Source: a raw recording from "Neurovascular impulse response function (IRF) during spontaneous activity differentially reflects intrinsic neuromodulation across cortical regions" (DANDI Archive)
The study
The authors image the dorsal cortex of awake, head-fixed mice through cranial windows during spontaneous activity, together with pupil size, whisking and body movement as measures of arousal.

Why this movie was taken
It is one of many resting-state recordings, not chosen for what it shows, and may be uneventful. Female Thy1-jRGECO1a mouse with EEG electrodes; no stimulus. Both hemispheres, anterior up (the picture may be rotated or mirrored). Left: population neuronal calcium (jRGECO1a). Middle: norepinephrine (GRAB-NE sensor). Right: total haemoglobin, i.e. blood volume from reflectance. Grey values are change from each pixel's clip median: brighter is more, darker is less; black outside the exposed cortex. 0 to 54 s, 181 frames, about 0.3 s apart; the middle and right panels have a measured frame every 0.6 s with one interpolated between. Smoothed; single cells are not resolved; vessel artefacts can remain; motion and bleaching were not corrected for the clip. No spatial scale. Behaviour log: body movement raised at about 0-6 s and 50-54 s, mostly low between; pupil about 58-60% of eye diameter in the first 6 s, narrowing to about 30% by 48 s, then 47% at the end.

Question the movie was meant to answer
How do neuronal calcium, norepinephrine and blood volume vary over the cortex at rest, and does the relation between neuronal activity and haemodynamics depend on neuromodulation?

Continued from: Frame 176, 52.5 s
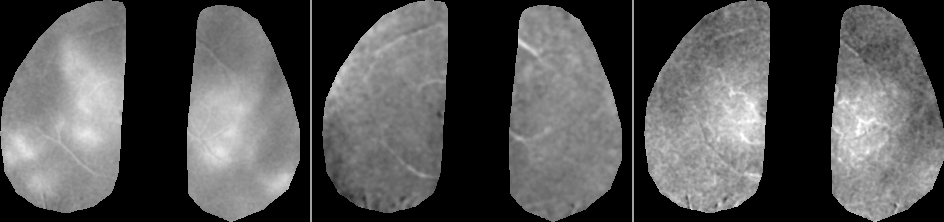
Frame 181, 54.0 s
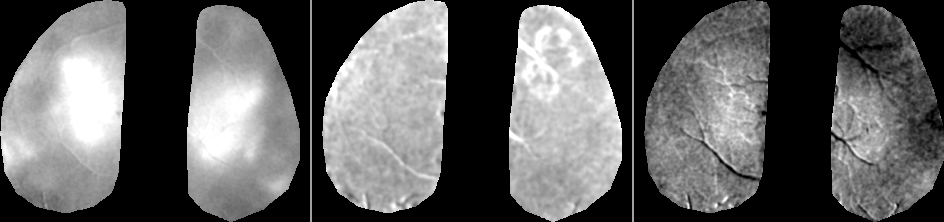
Strong norepinephrine release now probably accompanies arousal and restrains blood supply as sensorimotor cortex fires harder. The mirrored medial fields intensify from 52.8-53.1 s, one reaching the top of the display range while its partner fluctuates and peaks at 54.0 s. Movement-related input and recurrent excitation probably sustain them.

GRAB-NE climbs across both hemispheres, mainly from 52.8 to 53.4 s and further by 54.0 s, as expected of diffuse locus coeruleus output and consistent with the rewidened pupil. It rises even over the blood-retaining core, so lower absorption cannot easily explain all of it.

Total haemoglobin falls in surrounding cortex, and the medial core weakens by 53.4 s before recovering slightly, more in one hemisphere. Fine medial branches stay relatively full while larger vessels darken, so local dilation may be competing with wider norepinephrine constriction. Those larger vessels are oppositely bright in GRAB-NE and have paired edges, so movement or imperfect correction affects them. The one-sided anterior rings brighten in step with the whole sensor field and probably mark uneven sensor expression. The clip ends before showing whether this firing recruits more blood.

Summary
Cortical excitatory neurons fire in shifting, often mirrored patches, probably through recurrent, callosal and thalamic drive. Active tissue recruits arteriolar dilation, on top of a shared blood swing that runs opposite to norepinephrine. In the moving mouse, medial firing at 0.6-0.9 s and about 3.9-4.8 s drew blood at 1.2 and 4.8 s, but GRAB-NE pulses near 2.4 and 7.2 s each coincided with a trough. As the pupil narrowed, GRAB-NE fell and blood volume was generally higher. Patches then rarely lasted beyond one 0.3 s sample, alternating between bursts and silence, with blood following by about 0.6-1.5 s (13.2-15.0, 18.6-20.1, 31.8-33.3 s). A large one-sided burst at 39.3 s produced one-sided hyperaemia at 40.2 s. Other swings, notably at 27-30 s, spread beyond recent firing. With renewed movement, mirrored medial cortex fired steadily from 50.1 s and filled at 51.0-51.6 s. GRAB-NE then climbed, surrounding blood fell and a medial hyperaemic core persisted to 54.0 s.

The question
Partly. Calcium varies fastest and most locally, and local blood follows it after about 0.6-1.2 s. GRAB-NE varies mainly together across both hemispheres, follows the pupil (r about 0.8 in 2 s means) and opposes whole-field blood (r about -0.75). Noradrenergic axons elsewhere also track pupil and whisking across dorsal cortex [PMC10238096], and visual cortex has separate local and global, pupil-linked haemodynamic components [PMC4922613]. Local blood gained per unit of local calcium is similar in moving and calm periods (about 0.14-0.17 uM per 1% dF/F), so neuromodulation here appears to shift the shared vascular level more than the local response. The clearest mismatch is 5.4-7.2 s, when strong broad firing meets high GRAB-NE and draining vessels. Absorption is a weak explanation: fluorescence was corrected for haemoglobin, and a sensor unable to bind norepinephrine, in another mouse, brightens slightly with blood. Vessel-shaped darkening during strong hyperaemia (33-34 s) may still be residual error. One animal, movement, bleaching and few arousal changes prevent a causal answer, although GRAB-NE recovers at 52-54 s, so bleaching alone cannot explain its fall.

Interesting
1. In the calm period calcium patches burst and fall silent between successive samples (19.8-20.1, 39.0-39.6, 43.5-44.4 s), whereas during final movement they persist for seconds. Drowsy slow-wave dynamics are possible, with moderate confidence; sampling every 0.3 s cannot resolve their frequency or spread. The recorded EEG and the full 10 Hz data could test this; callosal silencing would test the mirroring.

2. Similar firing draws unequal blood: medial and lateral patches at 20.1-22.2 s, and medial and posterolateral fields at 51.3-52.2 s. Regional differences in interneuron recruitment or arterial supply could explain this, with low to moderate confidence. Fitting response functions for each region over many events, with interneuron imaging, would test it.

3. GRAB-NE steps up as blood begins to fall (16.2, 25.8, 28.2, 52.2 s), while at 52-54 s the active medial core keeps its blood. Local dilation may resist wider noradrenergic constriction, directing blood to active cortex. Confidence is moderate for the core and low for single vessels, because movement affects their edges. Two-photon diameter measurements with adrenergic blockade or locus coeruleus silencing would test it.

